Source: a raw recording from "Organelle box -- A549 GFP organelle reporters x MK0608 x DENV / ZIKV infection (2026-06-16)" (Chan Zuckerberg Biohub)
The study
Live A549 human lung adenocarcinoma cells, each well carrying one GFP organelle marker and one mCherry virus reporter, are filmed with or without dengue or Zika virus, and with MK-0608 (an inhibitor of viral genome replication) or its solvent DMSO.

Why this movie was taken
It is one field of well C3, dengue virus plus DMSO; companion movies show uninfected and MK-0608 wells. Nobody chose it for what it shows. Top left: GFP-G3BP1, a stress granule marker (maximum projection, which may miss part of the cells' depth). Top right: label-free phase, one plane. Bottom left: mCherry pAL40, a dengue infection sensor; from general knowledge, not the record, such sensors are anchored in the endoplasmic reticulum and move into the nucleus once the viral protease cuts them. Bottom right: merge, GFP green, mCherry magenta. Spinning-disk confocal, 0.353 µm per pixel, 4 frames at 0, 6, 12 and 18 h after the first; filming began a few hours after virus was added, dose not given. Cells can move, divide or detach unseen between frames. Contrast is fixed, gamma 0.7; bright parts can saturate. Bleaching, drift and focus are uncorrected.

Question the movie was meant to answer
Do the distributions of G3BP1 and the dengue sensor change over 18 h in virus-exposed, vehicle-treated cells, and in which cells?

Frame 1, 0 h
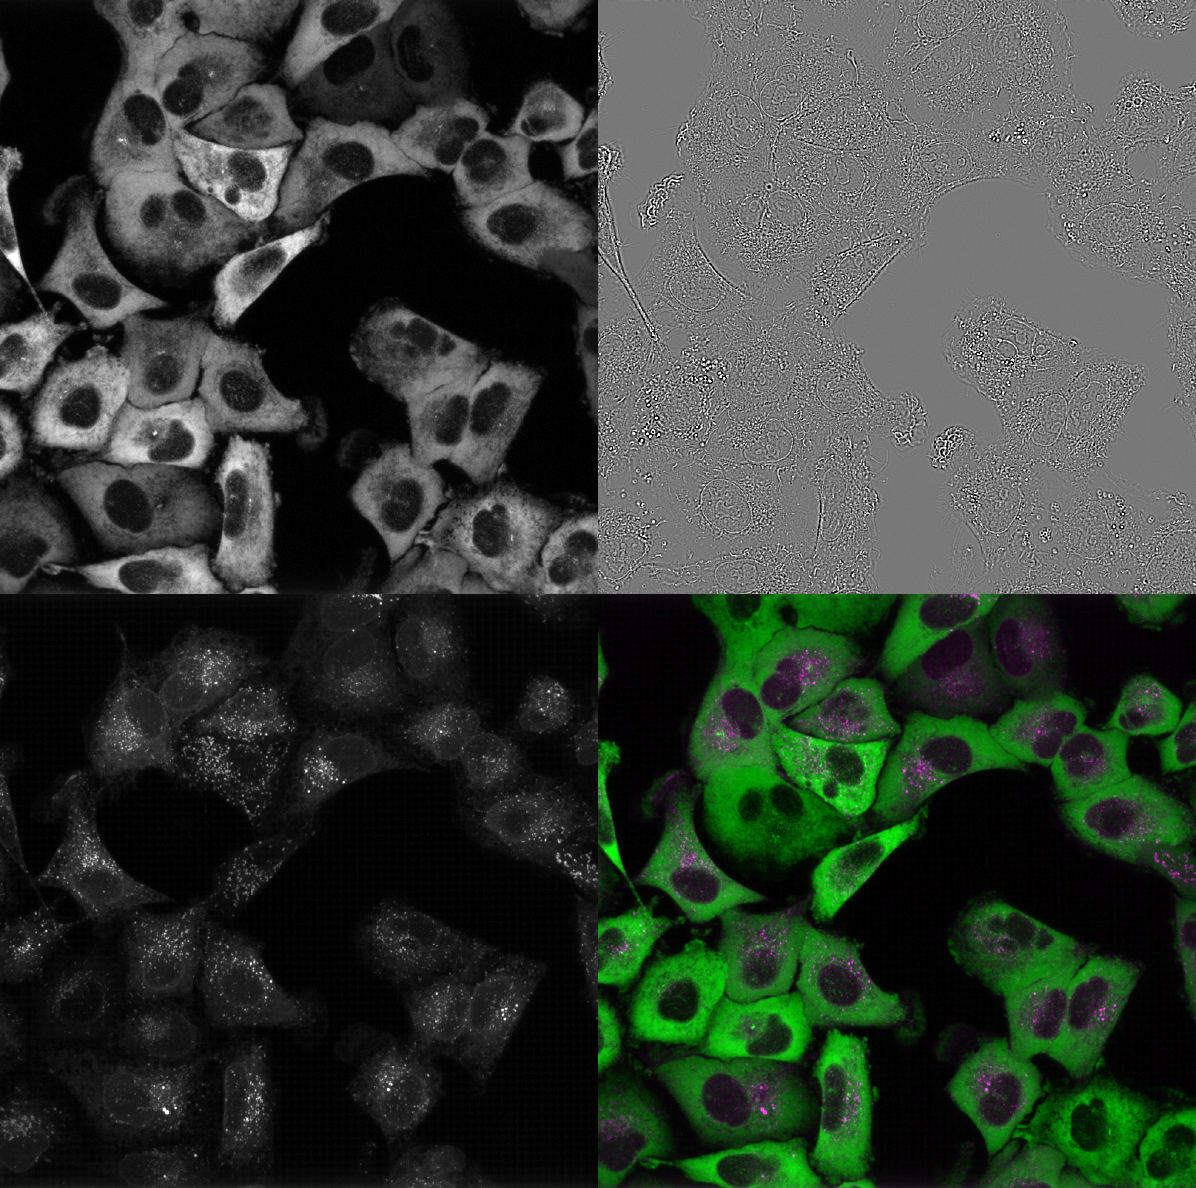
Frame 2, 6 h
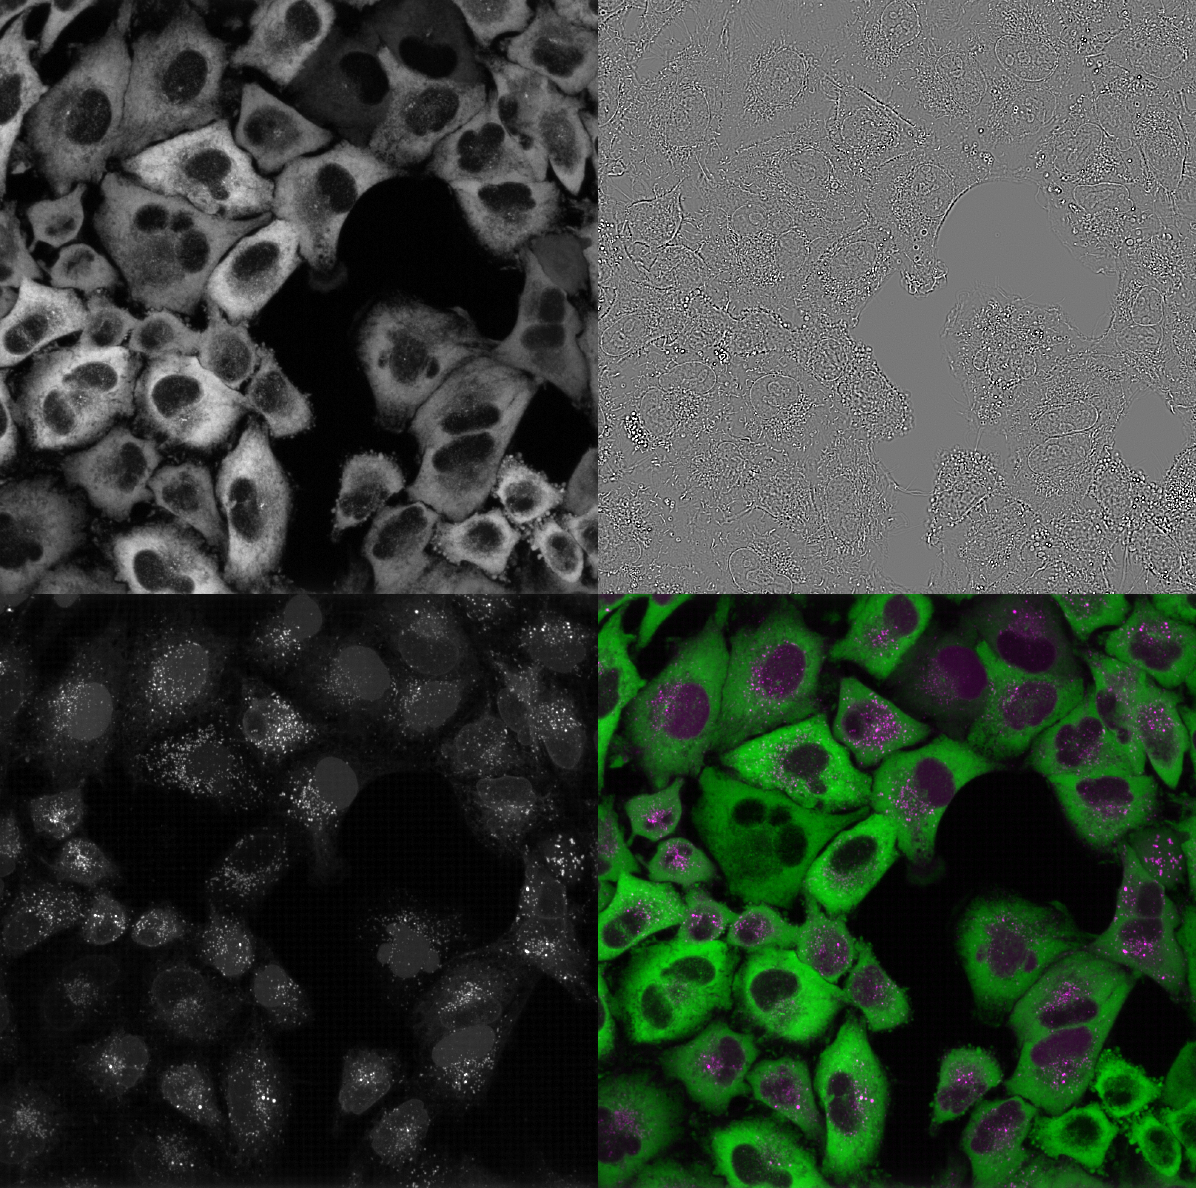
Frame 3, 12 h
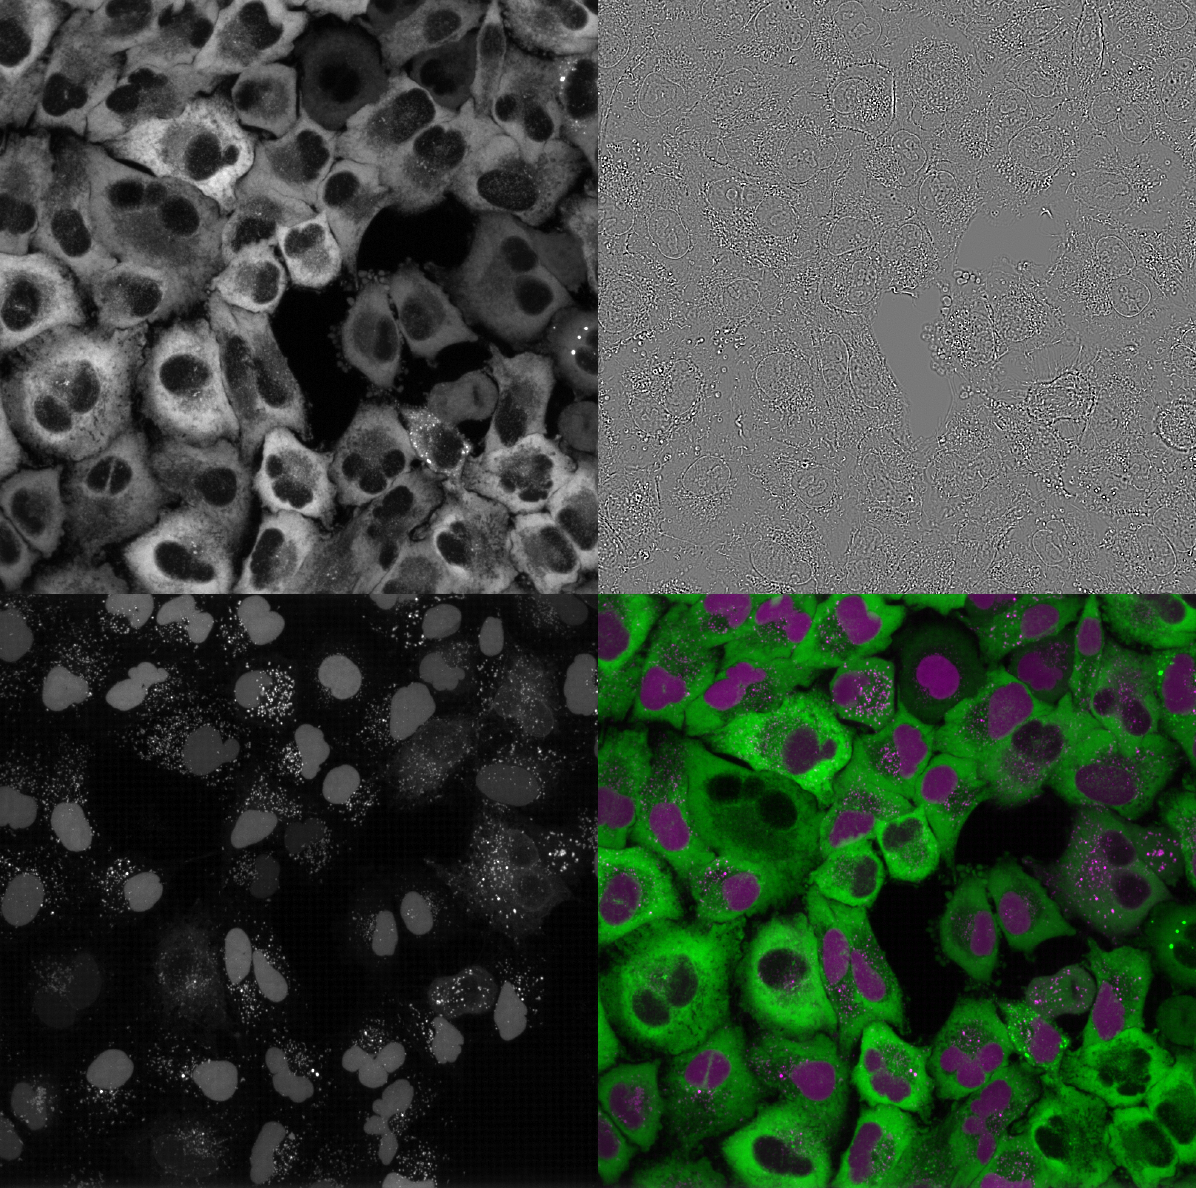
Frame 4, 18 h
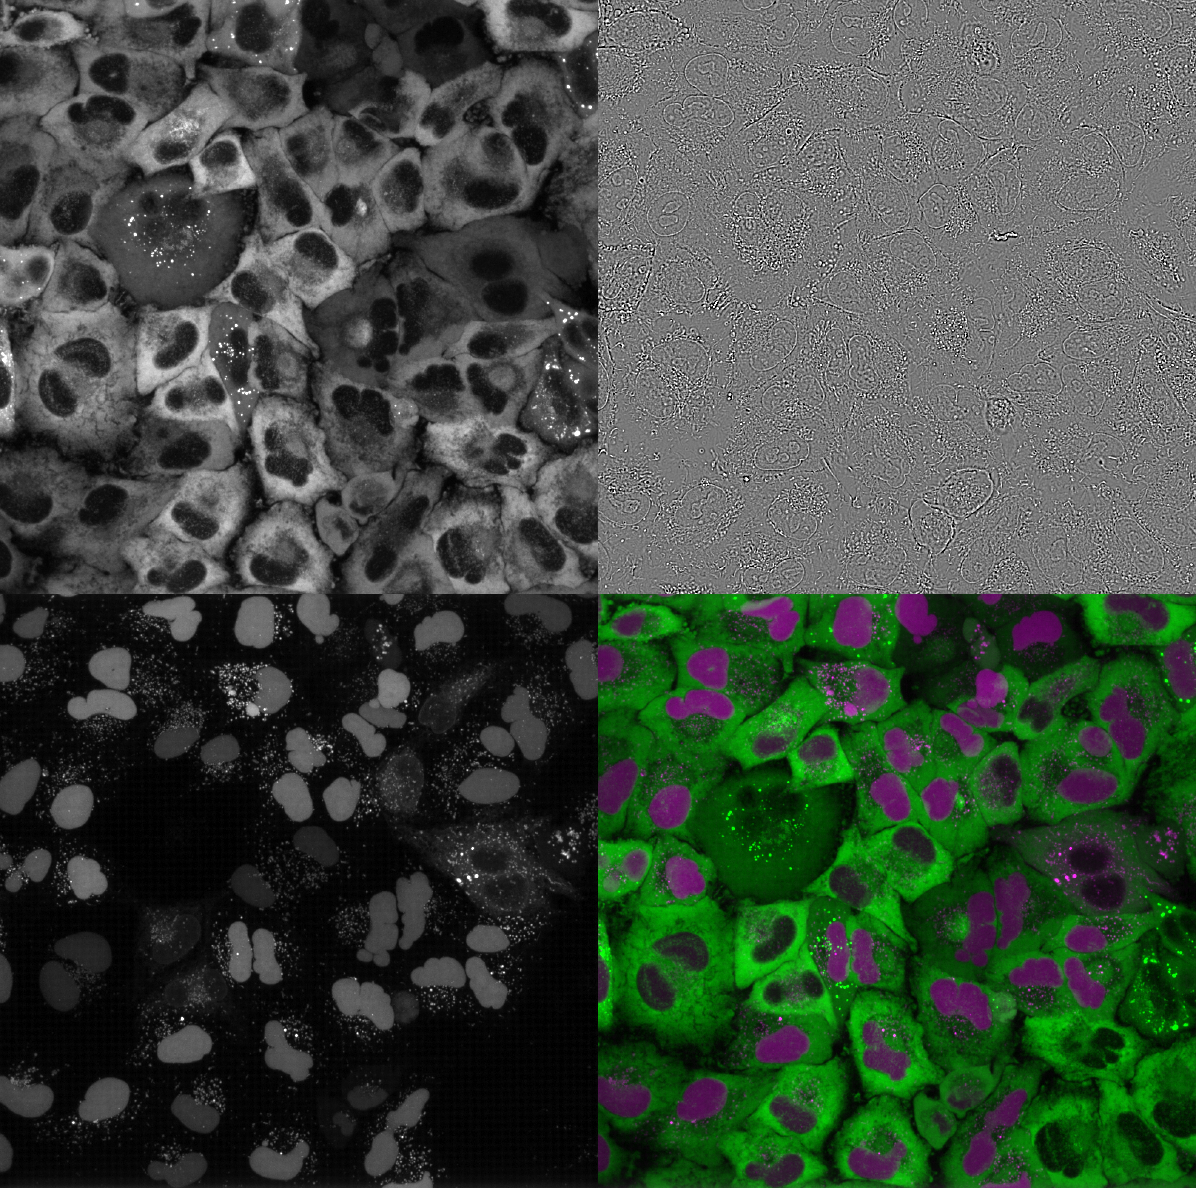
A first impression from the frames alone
Neighbouring responders with similar nuclear mCherry diverge: one forms G3BP1 foci, the other has a juxtanuclear G3BP1 zone. Seen: at 18 h one member of the pair has many bright foci in a dimmed, smooth cytosol, while its neighbour has diffuse G3BP1 and a round zone at its nucleus. Both nuclei hold cleaved mCherry. Inference: zone and granules might be alternative fates of the same G3BP1 pool, with viral sequestration blocking condensation. The cells could also differ in viral RNA load or PKR activation, or be caught in different phases of cycling granules. Matched nuclear mCherry does not prove matched viral load.

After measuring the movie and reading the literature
Infected neighbours differ; either-or fate not shown
Two touching dengue-infected cells with near-equal infection-sensor signal look different at 18 h, one with bright G3BP1 dots and one with a pale round patch by its nucleus, but a count of 165 infected nuclei is too weak to show that cells choose one or the other, and a few cells show both.

The test that the idea needs, whether zones and granules avoid each other cell by cell, came out inconclusive. Of 165 sensor-positive nuclei in four fields of one dengue well, 27 were scored with a zone, 17 with foci and 1 with both, against 2.8 expected (Fisher p=0.29). With so few cells only zero overlap could have been significant. An automated repeat gave 7 of 174 against 4.6 expected, but missed this pair's own disc and other visible zones, so it counts for neither side. Dense filming and stains for dsRNA, phospho-eIF2α or RNase L bodies do not exist here.

The observation itself is real. At 18 h the left cell of one pair has 34 bright foci in a smooth cytosol, and the right cell almost none but a pale disc about 8 µm wide in the concavity of its nucleus. Nuclear sensor medians are 0.259 and 0.237, and projected G3BP1 totals are similar. Neither had foci at 12 h. One cell at the site at 0 h and two at 6 h suggest sisters; the division was not seen.

Strict alternatives are contradicted, but by hand-picked cells. Five cells show a juxtanuclear bright region and foci together, one of them keeping both from 12 to 18 h; only one was scored so blind, and most have bright or mottled masses rather than the pale disc of this pair. Exclusion limited to pale discs therefore remains possible. Sequestration is not supported: the disc is dimmer than the cell's peripheral cytosol, and its excess over its halo is about 5% of the cell's projected G3BP1, though projection does not measure binding. Of 8 cells with clear foci at 12 h, 3 reduced or lost them by 18 h, 4 kept them and 1 could not be followed: foci can be impermanent, but cycling is unproven.

Zones go with infection: 27 of 165, against 0 of 36 uninfected (p=0.005) and 1 of 34 with MK-0608 (p=0.054); foci differ from uninfected (p=0.047) but not from MK-0608 (p=0.32). Controls are one field each and cells in a field are not independent. By inference the disc lies in the perinuclear replication region that flaviviruses build from ER (PMC10754076), where G3BP1 meets Zika dsRNA (PMC6613768). The foci may be stress granules or RNase L bodies. The nearest paper, PMC10830107, already shows that only some infected A549 cells make granules.

What is left as new is one live pair of probable sisters, matched for sensor, in different G3BP1 states. A selected pair like this is expected by chance among so many zone and foci cells. Cause and mechanism are untested.

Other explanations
1. Alternative fates, zone sequestration blocks condensation (first reader): about 15%. For: this pair; 1 of 165 v 2.8 expected. Against: 5 cells with both (unblinded); small zone share. The projected 5% does not measure bound G3BP1.
2. Cycling or transient granules explain this pair: about 30%. For: 3 of 8 cells reduced or lost foci in 6 h; sporadic oscillation in DENV-infected Huh7 stated in PMC5225315. Against: 4 of 8 kept them; 6 h sampling cannot show cycling.
3. Foci are RNase L-dependent bodies rather than stress granules: about 40%, compatible with 2 and 4. For: PMC10830107 says parental A549 form only these in response to dsRNA. Against: the same paper counts granules in infected A549 cells; no marker here.
4. Hidden viral RNA load or PKR difference: about 30%, not testable here.
5. Zone is centrosome/Golgi region, cell thickness or projection: about 25%. For: dimmer than peripheral cytosol, perinuclear, maximum projection. Against: 0 of 36 uninfected and 1 of 34 MK-0608 nuclei by the same scoring; some zones outshine all surrounding cytosol (main 352,328; other2 12,510).
6. mCherry bleed-through: under 3%; sensor-dark cells show both structures and zones do not match mCherry puncta.

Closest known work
Nearest: PMC10830107 (opened). A549; at 24 h 40% of WNV- and 10% of ZIKV-infected cells contain stress granules; parental A549 make RNase L bodies with dsRNA; granules and RNase L bodies generally mutually exclusive. Same: only some infected A549 cells form G3BP1 bodies. Differs: fixed cells; no dengue granule count and no juxtanuclear zone in the passages read.
PMC6613768 (opened): ZIKV, Huh7; about 10% of infected cells have TIA-1 granules; G3BP1 colocalises strongly with dsRNA. Differs: Zika, fixed.
PMC5225315 (opened): DENV/ZIKV suppress granules; earlier finding of few sporadically oscillating granules in DENV-infected Huh7. No zone comparison in passages read.
PMC4081823 (opened): DENV-2 RNA colocalises with G3BP1 in puncta (Figure S6, caption only). Differs: fixed, no zone.
PMC10754076 (opened): flavivirus, including DENV, gathers ER in perinuclear main replication compartments, live. No G3BP1 in passages returned.
PMC12282152 and PMC5066959 (abstracts only): G3BP1 at arterivirus replication sites without granules; granules next to rabies factories.
Left as new: live images of two probable sisters with matched dengue-sensor signal in different G3BP1 states, one example.

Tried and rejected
Automated zone-and-foci cross-table: fails positive controls, so discounted in both directions. Automated foci count: 8 uninfected A3 cells reached 5 'foci' from granular texture, so not used. Eye scoring: one scorer who had already seen the fields; in the crop centred on this pair (crop 2) the nuclei were merged and scored foci only, so the zone was missed; some zones belong to a neighbour in the crop; cells at (300,458) and (250,560) and the giant cell were not in the sample and (187,430) was scored foci only. Counting the pair's zone cell separately changes nothing (1 v 2.9 expected, p=0.18). Earlier I read the other4 foci strip as two cells; a check shows it is probably one. Excerpting: one pair was picked from a crowded field, and with 27 zone and 17 foci nuclei among 165 such neighbours can occur by chance. Maximum projection: can superimpose focus or cytosol thickness, changing disc brightness; it cannot readily make 34 discrete foci. Averaging: none. B3, D3_13, A3_4, B3_1 not opened (limit of five).

